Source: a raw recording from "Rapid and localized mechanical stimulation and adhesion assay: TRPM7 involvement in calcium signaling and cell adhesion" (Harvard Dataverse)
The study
The authors vibrate a soft gel beside single human umbilical vein endothelial cells (HUVECs) with a glass probe and record intracellular calcium. One series varies the gel coating; the other compares siRNA against the channel TRPM7 with non-targeting siRNA. They also measure cell adhesion in separate assays.

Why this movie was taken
It is one of many single-field recordings in the siRNA series, made in numbers because cells vary. This cell received non-targeting control siRNA 2 days earlier and sits on fibronectin-coated polyacrylamide (about 20 kPa, 37 C). Left: DIC. Right: same field, YPet/ECFP ratio of the Cameleon calcium sensor, higher meaning more calcium (blue <=1.5, cyan 2.0, green 2.7, yellow 3.7, red >=5). Brightness follows sensor fluorescence; colour in dim areas is unreliable. 40x widefield, no scale bar, about 0.4 µm per pixel (inferred). 25 unevenly spaced frames: every 30 s from 0 to 180 s, about 5-7 s apart from 290 to 340 s, then every 30 s to 610 s. The stimulus (about 207 Hz, probe tip 6 µm from the cell edge) fell in the unfilmed gap between frames 7 and 8; the probe's side is not logged. Fluorescence is smoothed and background-subtracted, with no bleach or drift correction.

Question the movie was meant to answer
Does the calcium ratio in this control cell differ before and after the vibration, and if so where and for how long?

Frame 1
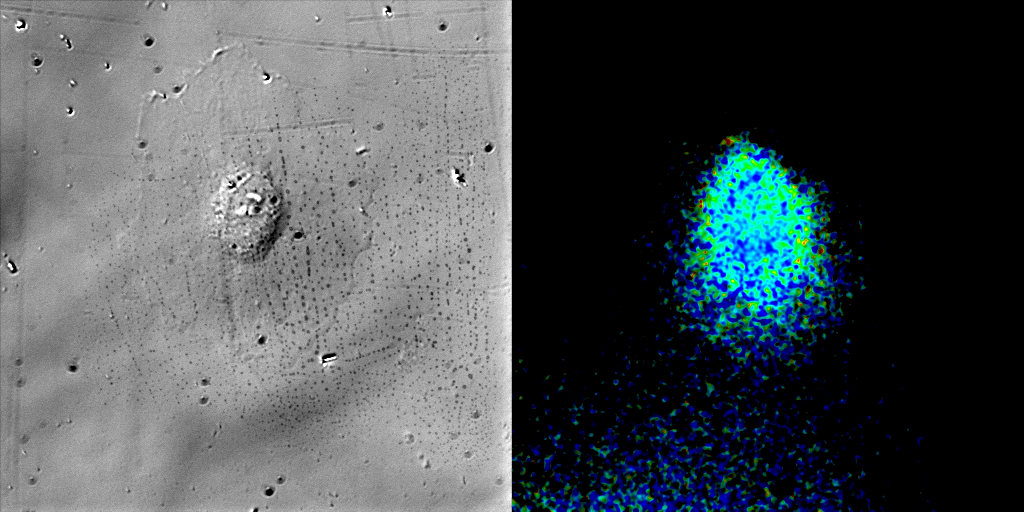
This is a single endothelial cell spread on a soft fibronectin-coated gel. Its integrins probably bind the fibronectin and link it to actin, so gel movement can pull on the cell's membrane and cytoskeleton. Endothelial cells normally keep cytosolic calcium near 100 nM by pumping it out of the cell and into the ER. Opening plasma-membrane channels or ER release channels lets calcium flood back down that steep gradient. TRPM7 is one candidate entry route, and the non-targeting siRNA should leave it intact, so this cell serves as a control for how an unsilenced cell responds to vibration. Cameleon reports the result: calcium binding to its calmodulin domain folds the sensor and raises YPet/ECFP.

Before stimulation, the cell appears to be at rest. Its thick, granular, vesicle-rich body sits behind a broad, thin lamella with an irregular, ruffled margin, suggesting it is attached and well spread. The ratio over the body and surrounding cytoplasm is mostly near 2, with no coherent hot region or wave. The fine speckle, and the high values along the dim rim, are more likely noise than calcium microdomains. The outer lamella is too thin to give readable sensor signal, so calcium there is unknown. One frame cannot show whether this baseline is steady.

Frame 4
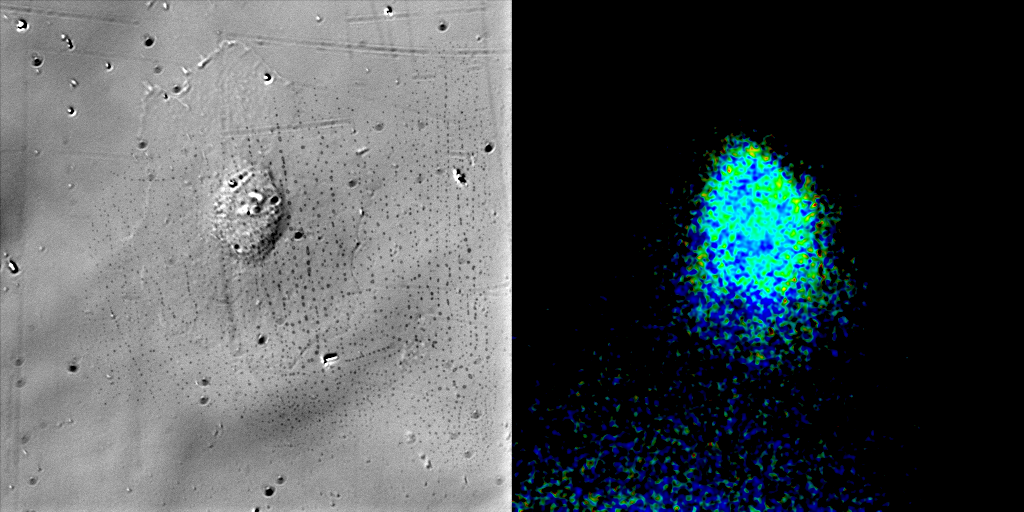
The cell holds its calcium steady while its edge remodels in a directed way. Over the body the ratio stays near 2 in all four samples, with no sustained rise or spreading wave; the speckle reshuffles each time, as noise would. Pumps extruding calcium and refilling the ER are probably balancing a small leak, although a brief spike between samples would be missed. A slightly lower patch over the lower body persists, so it probably reflects nuclear or optical differences rather than a calcium event.

Meanwhile the broad lamella ahead of the body pushes its ruffled margin out by 1-2 µm, and a fold appears just behind one side. Rac- and Arp2/3-driven actin assembly probably lifts membrane that has not gripped the fibronectin. One flank beside the body instead draws inward by about 3 µm, leaving a pointed corner behind as if an adhesion still holds it there. The body barely moves, so this is a change of outline without clear migration, and it proceeds without a detectable calcium rise in the body. By the stated 30 s schedule, this is nearer 90 s, still before vibration.

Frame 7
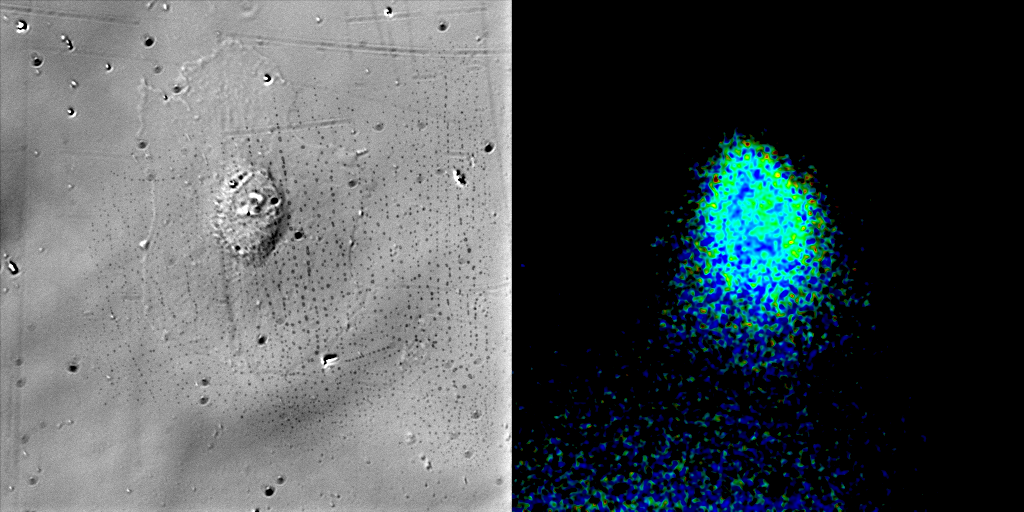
The cell is still holding calcium at rest in what should be its last recorded sample before vibration (the seventh frame, about 180 s by the stated schedule). The ratio averaged over the body and nearby cytoplasm stays between 2.00 and 2.03 in every baseline sample, with no downward drift, so bleaching is not visibly shifting it. The lower patch in the rear of the body persists at about 1.95. This gives a firm baseline: changes of a few hundredths are flicker, and a later regional rise of a few tenths would be real.

The cell is changing shape. Its front ruffles weaken but keep their outward position, while one flank draws in by another 2-3 µm. The small bright knob there is the flank's pointed corner, which thickens and is then pulled inward by about 5 µm over the last minute, as expected when an adhesion lets go under tension. The low part of the opposite flank spreads outward by about 5 µm, probably by actin-driven protrusion. Vacuoles at the two ends of the body also move apart, by roughly 8% since the start, so the body is beginning to elongate without migrating, and with no detectable calcium change.

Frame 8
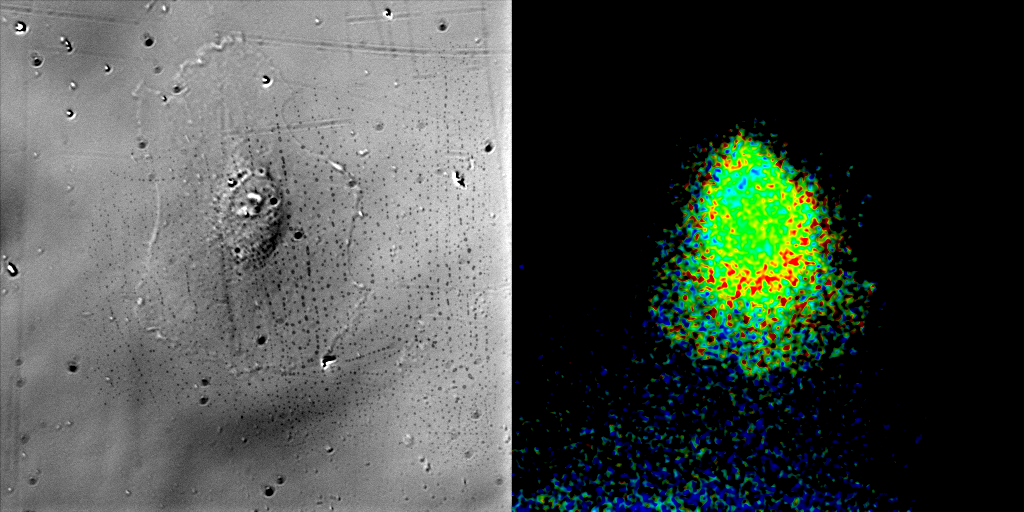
The cell now holds far more cytosolic calcium than at any time in its baseline. This is the eighth frame, about 290 s by the stated schedule, so it should be the first after vibration. The ratio rises everywhere the sensor can be read, from 2.0 to about 3.0 on average. It is uneven: the body reaches about 2.8, while a band of cytoplasm just behind it reaches about 3.3, and the thin cytoplasm farther back rises from about 1.7 to 2.4. The band is well lit, so the gradient there is real. In HUVECs vibrated this way, the cell-wide rise needs entry through stretch-activated channels followed by PLC- and IP3-driven ER release (PMC3203865), so both probably contribute here, perhaps with TRPM7 among the entry routes. The higher band may mark ER-rich cytoplasm or lie nearer the entry site. The unfilmed gap hides onset, origin and true peak, and a spontaneous rise remains possible.

The margin has changed too: the front ruffle is thicker and about 3 µm farther out, folds outline the rear and both flanks, and the flank knob is gone as that flank has drawn in slightly more. The body stays in place and has elongated a little further. These shape changes were already under way before vibration, so they need not be responses to it; a focus shift may add to the contrast.

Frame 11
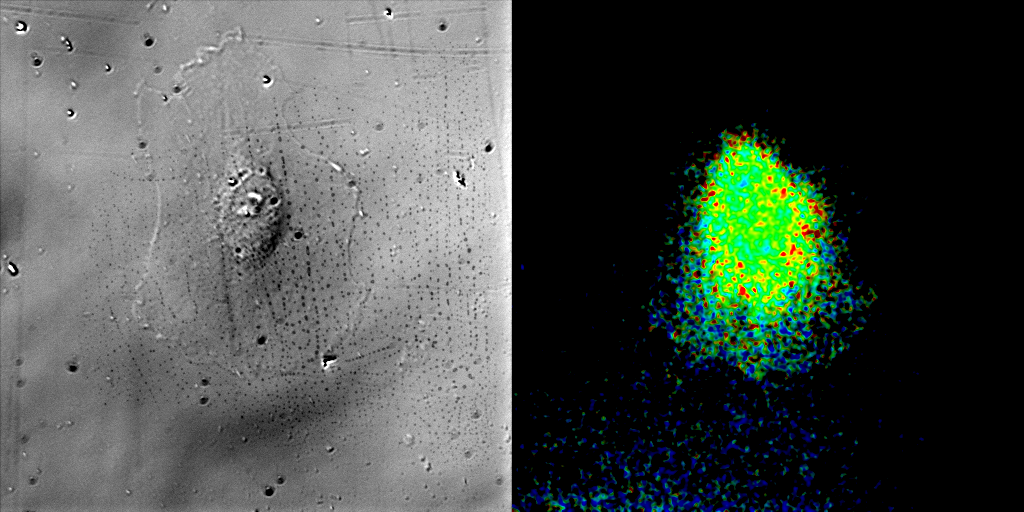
The cell is starting to clear calcium from the cytoplasm behind its body, while the body itself stays fully elevated. By the stated schedule these four samples span only about 17 s, 290 to 307 s. The ratio in the band just behind the body falls from about 3.3 to 2.9, and the thin cytoplasm beyond it from about 2.4 to 2.2. Over the body the ratio holds at about 2.8, and the front of the body, which began slightly lower, rises to match it. Calcium therefore becomes more even across the cell.

Thin cytoplasm has much membrane per volume, so plasma-membrane pumps, helped by ER uptake, could clear it sooner. Calcium may also be spreading from the high band toward the front. The thicker body, including the nucleus, would then gain and lose calcium more slowly, though its front rise is only a little larger than the noise.

The margin folds barely change and the body stays put, so there is no marked retraction at this stage of the calcium response.

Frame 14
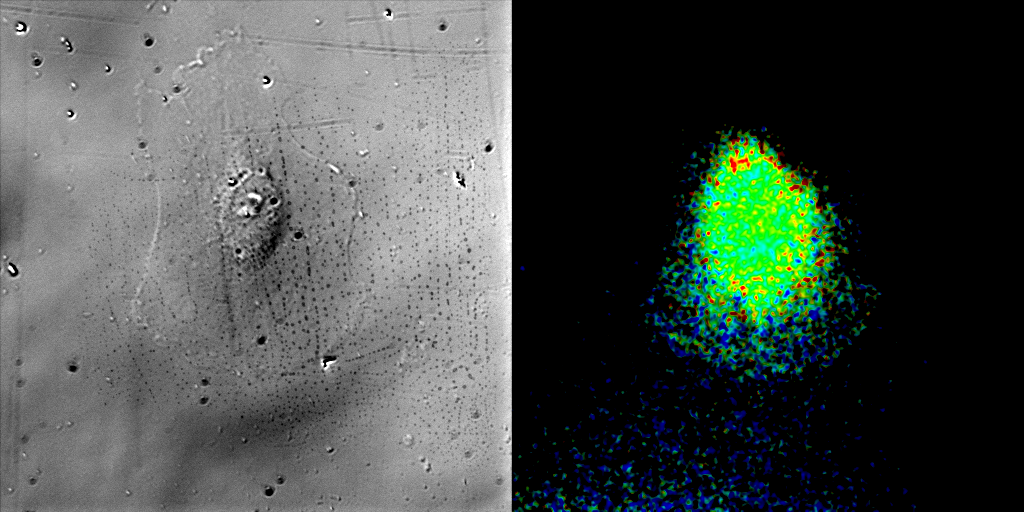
The cell clears calcium slowly and remains far from rest. By the stated schedule, these four samples cover about 19 s, roughly 307 to 326 s. The body's ratio eases from about 2.8 to 2.7, still keeping more than four fifths of its rise, with no sharp drop or new wave. The band behind the body falls to the same level as the body, so the early rear excess has gone, and the thin cytoplasm farther back drops from about 2.2 to 2.0. Plasma-membrane and ER pumps are probably outpacing a shrinking influx or release, with the thin rear cytoplasm emptying first.

The rear part of the body again reads slightly lower than its middle, as it did at rest. This fits a standing difference in thickness or nuclear sensor behaviour better than uneven clearance.

The folds at the rear and flanks fade gradually while the body stays put. Membrane is probably flattening as actin disassembles or tension eases, though a small focus drift would look similar. Nothing here shows that falling calcium causes it.

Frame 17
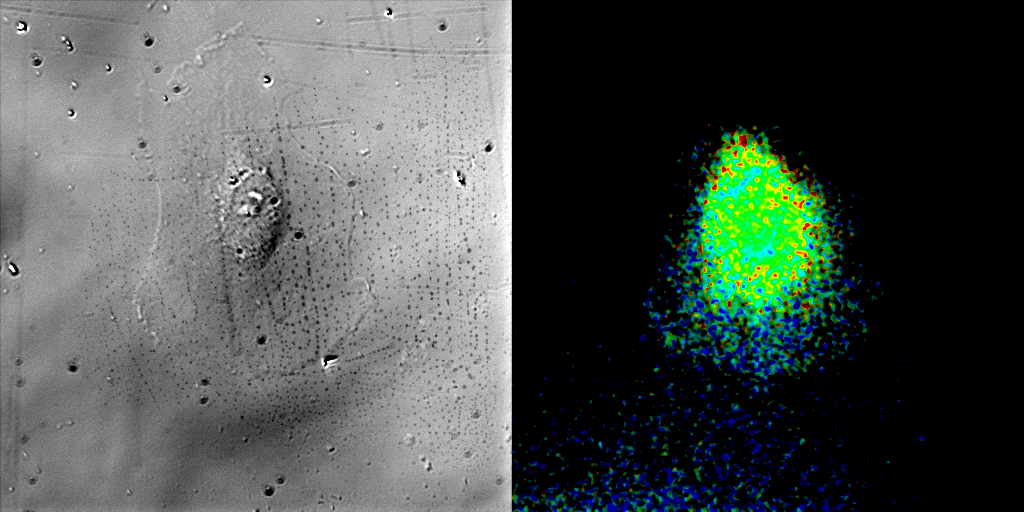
The cell now holds calcium on a raised plateau. Over the body the ratio stays between 2.7 and 2.8 in all four samples, about 0.7 above rest, and still retains more than four fifths of its rise. By the stated schedule they fall near 326, 333, 340 and 370 s, so even the final 30 s step brought little further fall. Only the thin cytoplasm at the rear keeps dropping slightly. Pumps are probably matched by continuing entry, perhaps through store-operated or mechanosensitive channels; slow calcium release from buffers or the ER could also hold it up. The rear of the body remains slightly lower than its middle.

The margin remodels mainly during the last step. Beaded front ruffles smooth into a more continuous fold, a new fold forms low on one flank, and the low part of the opposite flank pushes outward by about 2 µm while a bright thickening higher up fades. This mixed change favours local actin turnover over focus drift. The upper part of that same flank has begun to draw slowly inward, while the body stays attached.

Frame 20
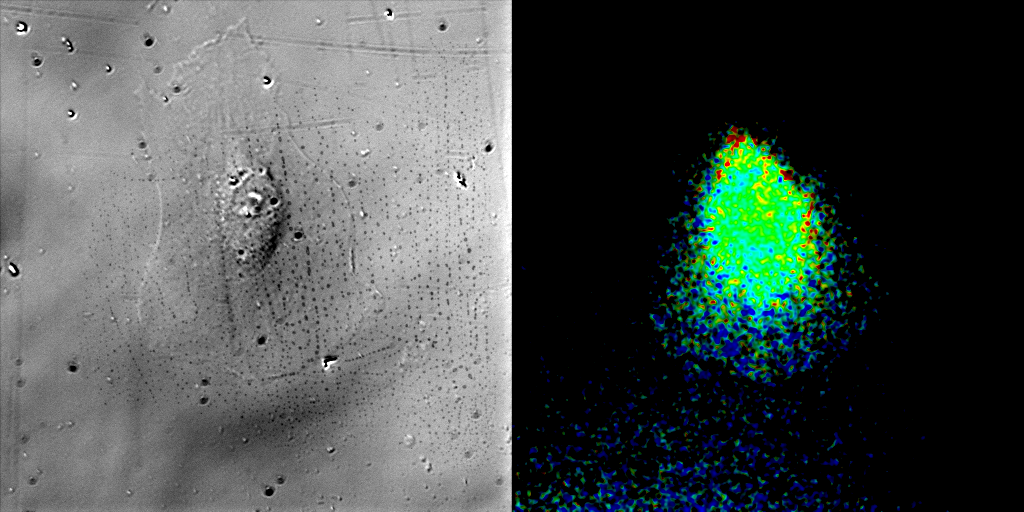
The cell is coming off its calcium plateau, fastest in the rear cytoplasm. By the stated schedule these samples span about 370 to 460 s. The ratio behind the body falls from about 2.7 to 2.4, and one flank falls similarly, while the body eases only from 2.7 to 2.6 and the cytoplasm just ahead of it stays near 3. No new wave appears. The fall is well beyond the baseline flicker, so it is a real decline. Pumps are probably gaining on a fading entry, and sooner in the thin rear than in the front and body. A purely uniform bleaching shift would not explain the regional difference. High values along the extreme dim rim cannot be read as local entry.

The cell also keeps changing shape. The low fold on one flank sharpens, then fades by the third sample. The upper part of the opposite flank draws inward by about 3 µm, while its low part and the front ruffle push outward by about 2 µm and the rear margin becomes a sharp continuous line. Contraction along one flank alongside actin-driven protrusion at the front and low flank would produce this, with the body attached throughout.

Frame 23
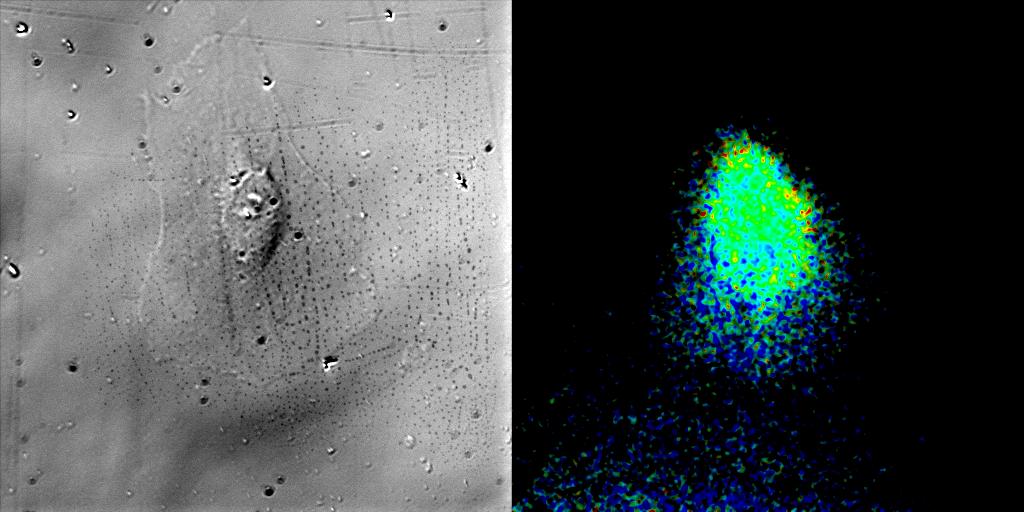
The cell continues to lower its calcium steadily and is still clearly above rest. By the stated schedule these samples span about 460 to 550 s. The body's ratio falls from about 2.6 to 2.4, and the cytoplasm behind it from about 2.4 to 2.2, each sample lower than the one before. The front still reads highest. Pumps are probably outpacing a dwindling entry throughout the cell, now including the body, which had lagged. Bleaching could add a little to such a drift, but the difference between front and rear would not follow from a uniform shift. No second rise or wave appears.

The margin remodels clearly. The front ruffle lasts through three samples, then flattens in the last. The upper part of one flank draws inward by about 3 µm and straightens into a long smooth line, as a margin under tension between two fixed points would. At the rear, the corner below the other flank moves outward and gains a fresh edge. The body stays attached and slightly elongates, so the cell is narrowing on one side while it extends at the rear, with no matching local calcium change.

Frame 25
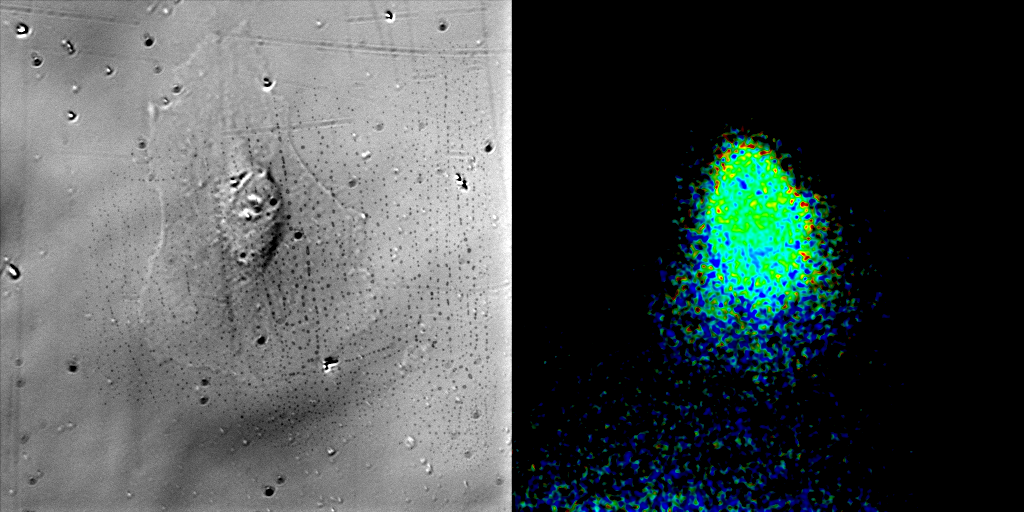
The cell ends the recording with calcium only partly recovered. By the stated schedule these samples fall near 550, 580 and 610 s. The body reads about 2.40, 2.45 and 2.38, compared with 2.03 before stimulation, so it still keeps roughly two fifths of its rise; the cytoplasm ahead of it is similar. The cytoplasm behind the body, at about 2.2, has lost most of its rise. The small bump in the second sample is flicker-sized, not a second response. Pumps and residual entry are probably nearly balanced over this last minute, though unequal bleaching of the two fluorophores could contribute to the offset.

Across the movie, the ratio averaged over the cell rises from 2.0 to 3.0 across the stimulus gap, takes nearly three minutes on film to lose half of that, and keeps about a quarter at the end. One cell cannot show whether TRPM7 carries this, or exclude a spontaneous rise.

The margin still moves: the front folds fade further, one front corner draws back and thickens into a knob, and the upper margin of the opposite flank tightens into a straight line that ends at a small bright point. Contraction between remaining adhesions probably continues while the body stays attached, without a matching calcium change.

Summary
This endothelial cell grips fibronectin, probably through integrins linked to actin, so gel motion can pull on its membrane and cytoskeleton. Pumps normally keep its cytosolic calcium low; opening plasma-membrane or ER channels would let calcium in, raising the Cameleon ratio. By the stated schedule, the ratio stays at 2.0 over the body and nearby cytoplasm from 0 to 180 s. At 290 s, after the unfilmed stimulus, it averages about 3.0, with 2.8 over the body and 3.3 in a band just behind it. The rear cytoplasm falls first; the body holds at 2.7-2.8 until 370 s, then declines steadily to about 2.4 at 610 s. In HUVECs vibrated this way, entry through stretch-activated channels triggers IP3-driven ER release (PMC3203865); slow clearance against lingering entry probably shapes the long tail here. Throughout, and starting before stimulation, the attached cell changes shape: its front and rear extend, its flanks draw in and its body lengthens.

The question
Yes, the ratio differs before and after. The seven baseline samples average 2.00-2.03. At 290 s the ratio is about 50% higher, everywhere the sensor can be read, including thin cytoplasm at the rear. Half of the cell-wide rise remains at 460 s and about a quarter at 610 s, so the excess lasts at least 320 s on film. At the end the body and front keep about two fifths to a half of their rise, the rear about a seventh. Bleaching is uncorrected, but the baseline is flat, and two sister control cells imaged similarly return to within about 0.05 of rest, so bleaching probably does not explain the excess. Those cells peaked higher, near 4.7-4.9, and recovered within about 25 s and 2 min, so this response is modest and unusually slow. The dim rim and front lamella are unreadable, and the gap hides onset, origin and peak. One control cell cannot exclude a spontaneous rise or show that TRPM7 carried the calcium.

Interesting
Calcium is highest behind the body at first, yet that region recovers most, while the front and body hold on. In migrating cells the plasma-membrane calcium pump is enriched at the front (PMC8158756), which would predict the opposite, so thin rear cytoplasm, slow nuclear exchange or lasting front entry may matter more here. Confidence is high in the pattern, low in the cause. Test: confocal ratio imaging with a calcium-insensitive sensor, then block store-operated entry or ER uptake.

One flank draws inward by about 10 µm from 290 to 610 s and straightens into a taut line. The other had drawn in by about 5 µm before stimulation, pulling its corner free as a knob. In other cells, actomyosin bundles pull on the adhesions at their ends (PMC4714978). Confidence is high in the movement, low in the cause or any link to vibration. Test: label actin and paxillin, measure traction, and inhibit myosin, with sham-stimulated controls.

Vacuoles at the two ends of the body move apart by about 20%, from the first minutes onward, so the body lengthens as the front and rear margins extend. Sample drift cannot change this spacing. The cell may be polarising or flattening. Confidence is moderate to high in the lengthening. Test: z-stacks with membrane and nuclear labels, with and without vibration.

